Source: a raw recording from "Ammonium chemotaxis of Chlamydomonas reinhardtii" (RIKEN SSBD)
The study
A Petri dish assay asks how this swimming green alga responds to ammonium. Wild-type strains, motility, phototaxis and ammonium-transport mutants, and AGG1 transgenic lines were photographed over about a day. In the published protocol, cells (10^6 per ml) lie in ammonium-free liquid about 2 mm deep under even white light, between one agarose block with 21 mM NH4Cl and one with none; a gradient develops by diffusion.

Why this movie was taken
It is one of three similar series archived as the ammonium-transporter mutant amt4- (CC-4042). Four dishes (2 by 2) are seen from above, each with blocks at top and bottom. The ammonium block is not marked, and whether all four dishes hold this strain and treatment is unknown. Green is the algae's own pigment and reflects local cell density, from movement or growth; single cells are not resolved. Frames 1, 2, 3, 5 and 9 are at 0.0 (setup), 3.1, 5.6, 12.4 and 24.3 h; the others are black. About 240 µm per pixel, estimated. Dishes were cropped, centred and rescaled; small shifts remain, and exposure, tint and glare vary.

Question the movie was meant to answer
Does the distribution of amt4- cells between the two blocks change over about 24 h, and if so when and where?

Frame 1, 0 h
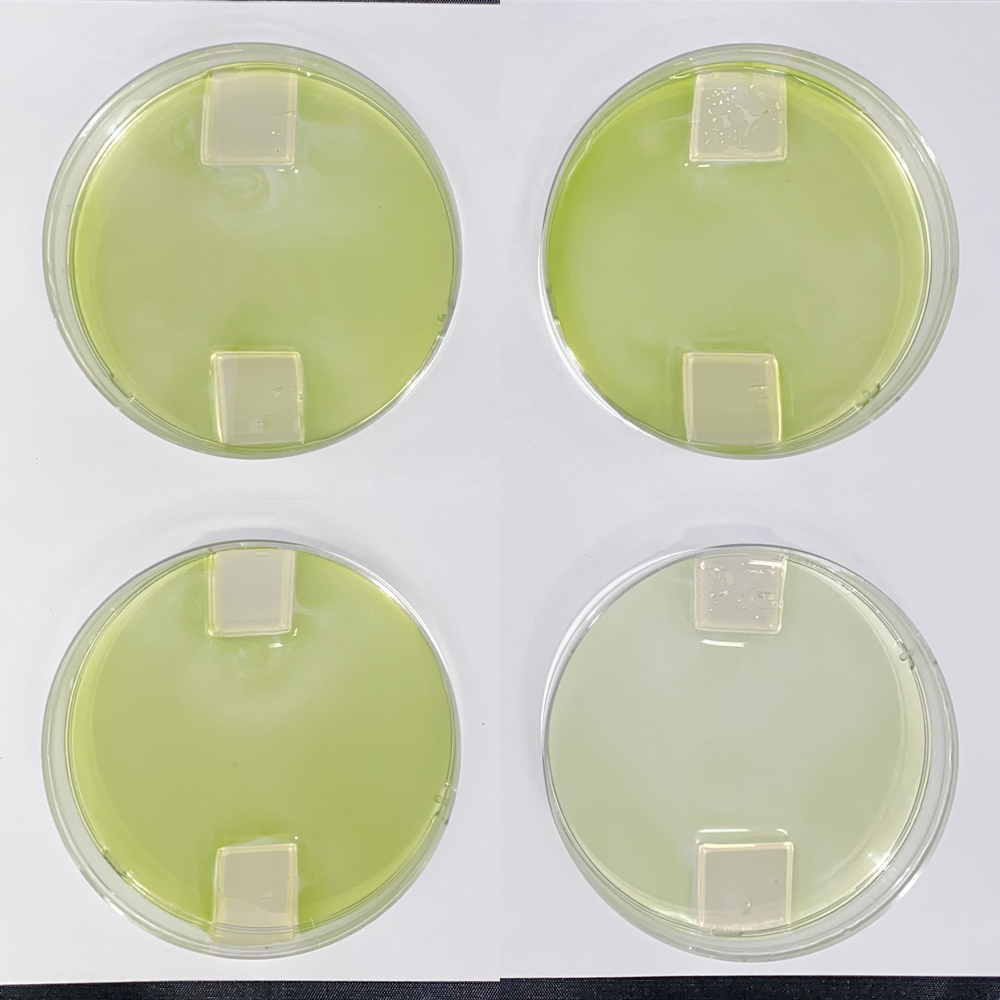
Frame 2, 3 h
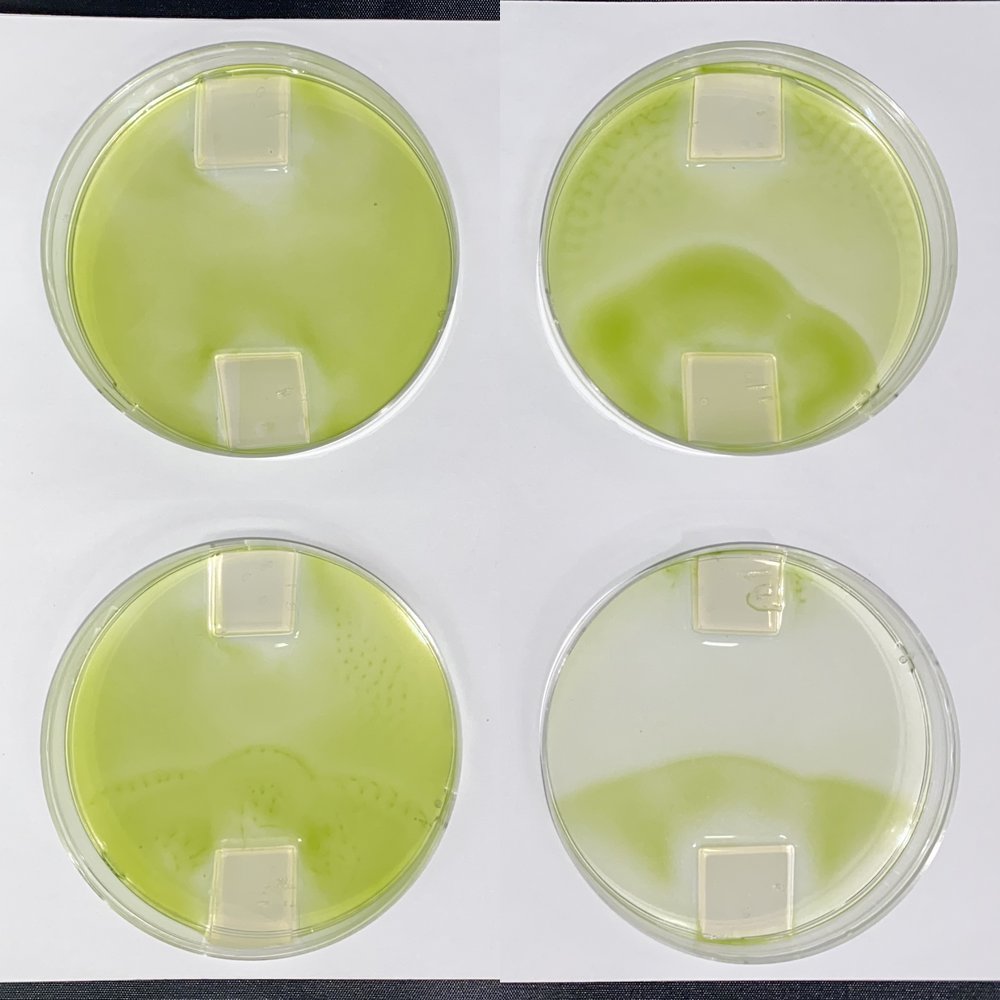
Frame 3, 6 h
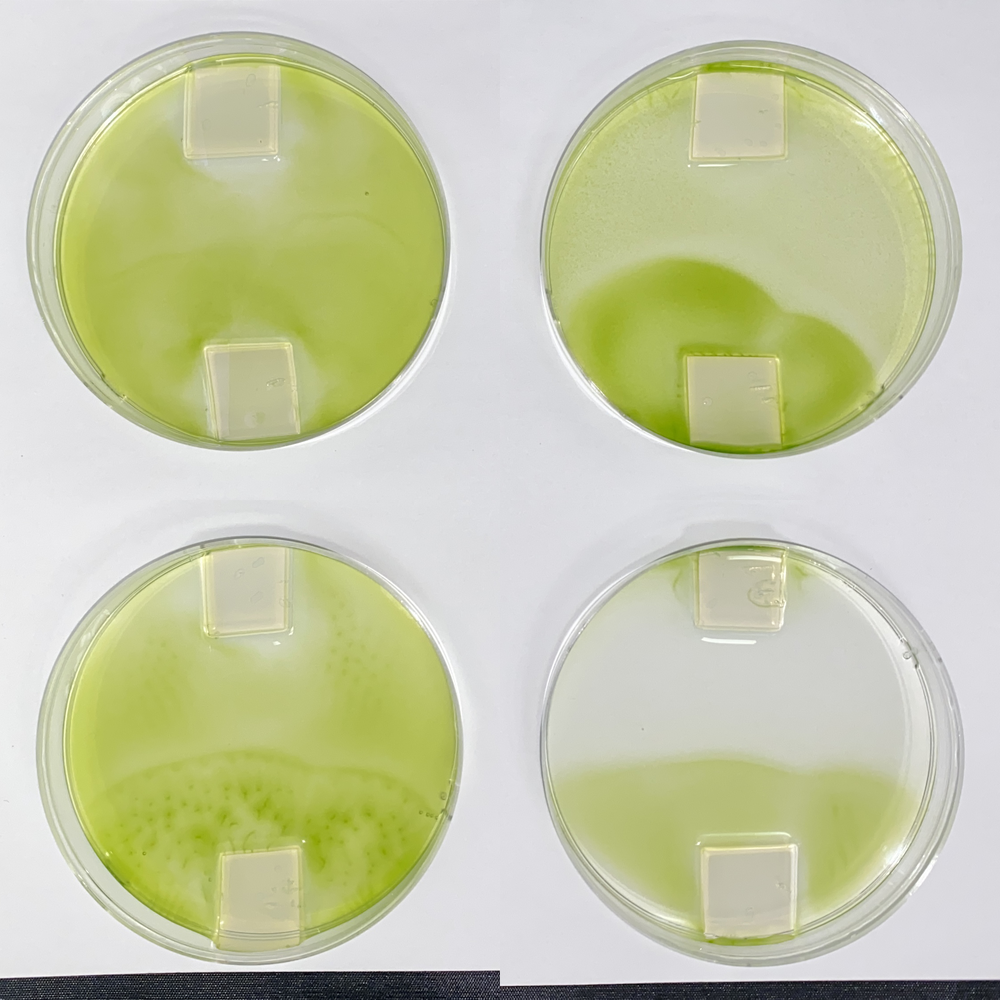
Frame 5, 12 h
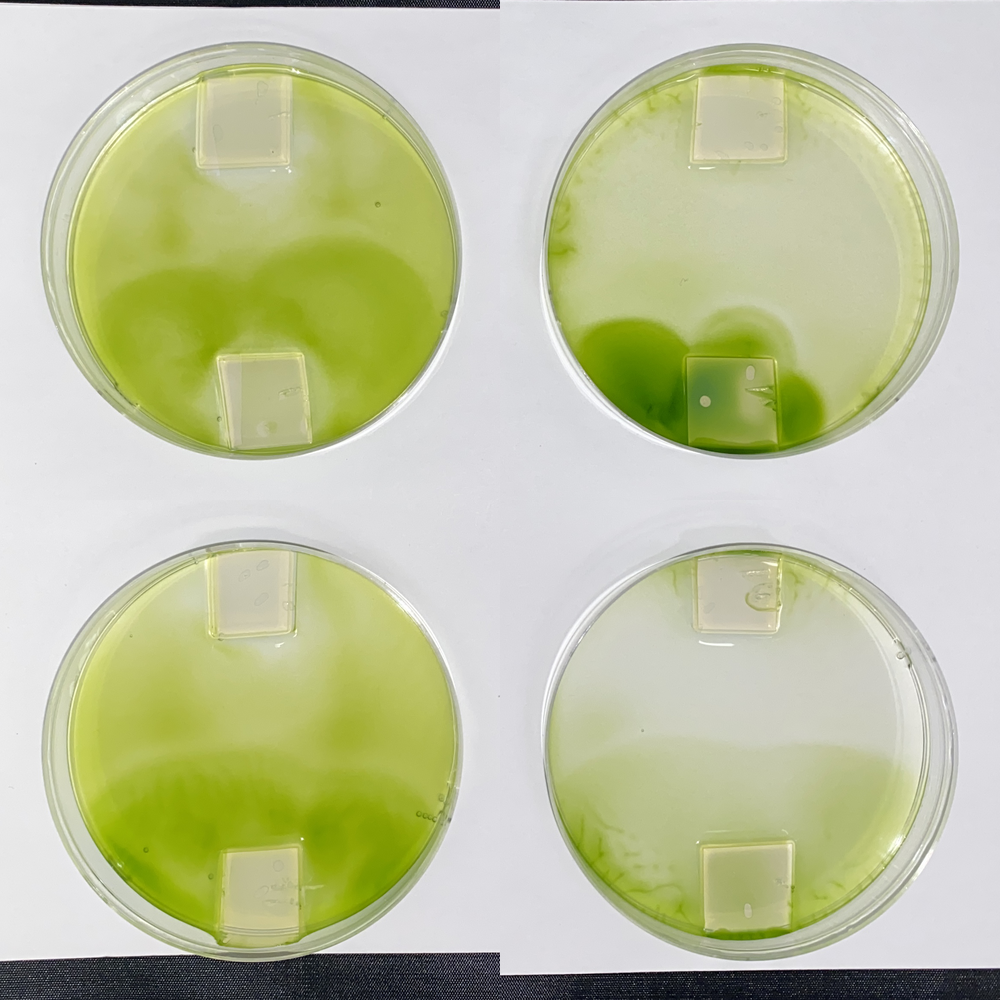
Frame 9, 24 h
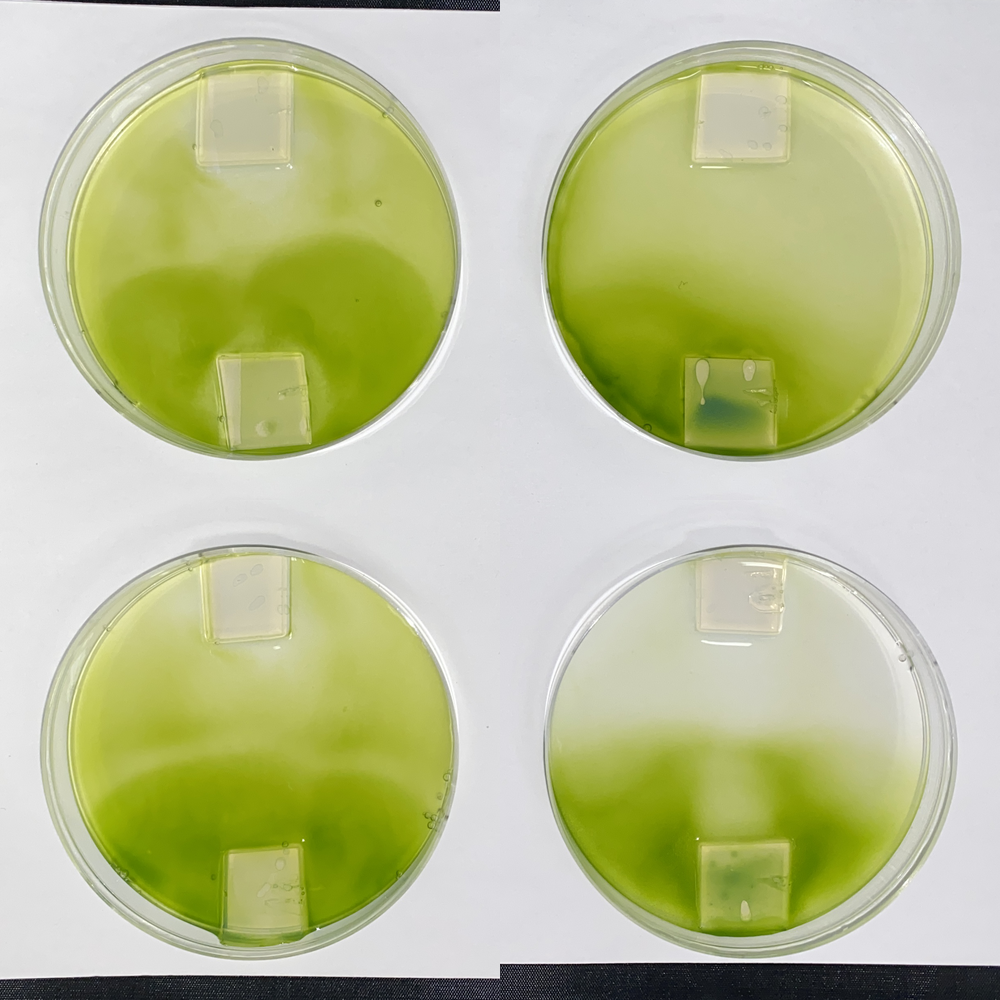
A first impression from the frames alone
The arch deepens in place without emptying the far half, so much of it may be a growth print rather than a migration pattern. Seen: between 6 and 12 h the block-side half of both left dishes greens strongly inside a defined arch, while the far half hardly pales, unlike both right dishes, where it empties. The outlines then barely move to 24 h as the interior deepens. Established: nitrogen resupply restores growth and chlorophyll in nitrogen-starved algae. Inference: cells that have settled or swim little may be recording where ammonium reached, so a late arch in this assay could be scored as chemotaxis without net migration.

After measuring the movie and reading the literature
Late green arch mostly looks like local greening
In two of four dishes of swimming algae, the half near one agar block grew much greener while the far half lost almost none of its green, so most of the late green was probably made on the spot rather than carried in by cells swimming across the dish, although cells were not counted.

The tests that would decide this, cell counts and chlorophyll per cell in each half, cannot be run on these photographs. What follows concerns green signal. I assume the lower block holds ammonium because green gathers there.

The observation is confirmed in both named dishes. From 5.6 to 24.3 h the near halves rose 1.70- and 1.77-fold, while the far halves ended at 0.98 and 1.01 of their starting signal. Far loss equals 5-6% of near gain, or 1-12% after registration and three tone curves. Photo-to-photo noise allows roughly 10%. The same measure detects emptying: the upper right far half halved by 12 h.

The outline claim needs narrowing. In the upper left dish it was fixed from 12 to 24 h at 8 of 9 columns, but had moved 4-5 mm on one side between 6 and 12 h. In the lower left, 6 of 9 columns returned to within 1 mm of the 3 h edge after a small excursion.

Local greening is the best explanation, about 70%. The published doubling time matches the rise from 6 to 12 h, and near-half pattern persists to 24 h (0.86, 0.63) where the right dishes' does not. Against it, growth after 12 h is slower than predicted, the right dishes do not gain from 6 to 12 h, and a far half that grows and exports cells would look similar. The upper left far half did rise and fall back. I withdrew far-half pattern persistence as evidence: dishes that emptied scored about as well.

That the arch forms without swimming is not shown. The lower left outline and plume-like dots appear at 3 h, before most greening, which suggests swimming cells drew it and greening filled it.

Across three movies, 5 of 12 dishes meet the combined rule, chosen after seeing the data: two here, three on 24 January (one with a clear rise and fall in the far half), none on 20 January, when both left dishes emptied. Strains are unmarked, so no claim about amt4- follows.

The nearest paper I opened, PMC10319813, is the source. It already reports that paralysed pf14 stays at or below index 2 at 24 h and sets its cut-off accordingly. What remains new is a signal budget for particular dishes. My index comparison is only suggestive, since one dish meeting the budget rule corrects to 2.03, just above that cut-off. The practical lesson is modest: check whether the far half empties before reading a late arch as migration.

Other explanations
1. Growth in the far half hiding export to the near half: about 18%. UL and 24 Jan UL far halves rise then fall. Not excluded without counts.
2. Net transfer of the original far cells as main source: about 4%. It needs a matching far loss; 1-12% is found, and the measure sees emptying elsewhere.
3. Movement within the near half, settling, unclumping or cells moving out from under the block or off the rim, both excluded from the ROI: about 5% as main cause. LL plumes smooth out between 5.6 and 12.4 h.
4. Exposure, tint, glare, tone curve or ROI: about 3%. Paper stable; three tone curves agree.
5. A poorly swimming strain on the left: compatible with greening, not opposed to it; unlabelled. Plume-like dots in LL argue against full paralysis there.

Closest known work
Nearest: PMC10319813 (opened, main text). Same assay and strain list; its pf14 control and CI cut-off already deal with growth. Left as new: only the near/far signal budget and fixed-outline deepening in particular dishes.
PMC11621555 (passages opened): NH4 chemotaxis lanes, 'biomass density', paralysed pf18 reduced; no growth print in passages read.
PMC5704542 (passages opened): NH4Cl after 72 h starvation; cell number and total chlorophyll nearly unchanged at 5 h, recovery by 24 h. Supports greening, but warns it is not always fast; the starvation was much longer.
PMC8707240 (passages opened): recovery of pigment and photosystem; not spatial.

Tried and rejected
Far-half pattern persistence as evidence of non-swimming: withdrawn, because dishes that emptied score similarly (UR 0.60, 20 Jan UL 0.62) and 24 Jan UL scores 0.86 while its far half fell 27%.
Outline fixed from 6 h in UL: withdrawn.
Chemotaxis index comparison: weak. Dividing 24 h by 0 h gives 1.71, 1.91, 1.45, 1.56 for the four left dishes of 27 and 24 Jan, under the pf14 ceiling of 2, but 24 Jan LR, which meets the budget rule, gives 2.03; uncorrected, 2 of 4 left dishes reach 2 (2.47, 2.01). My ROI and correction are not the authors'.
Exposure drift: rejected. Blue channel: near saturation, not used.
Could processing make it? Photos are single exposures, not projections, but cropped, rescaled, compressed and only five per day. Half-dish averages hide movement within a half; block and rim are excluded; depth is summed; registration scores were modest (0.42-0.55 for earlier LL frames). None readily creates a near-only 1.7-fold rise.

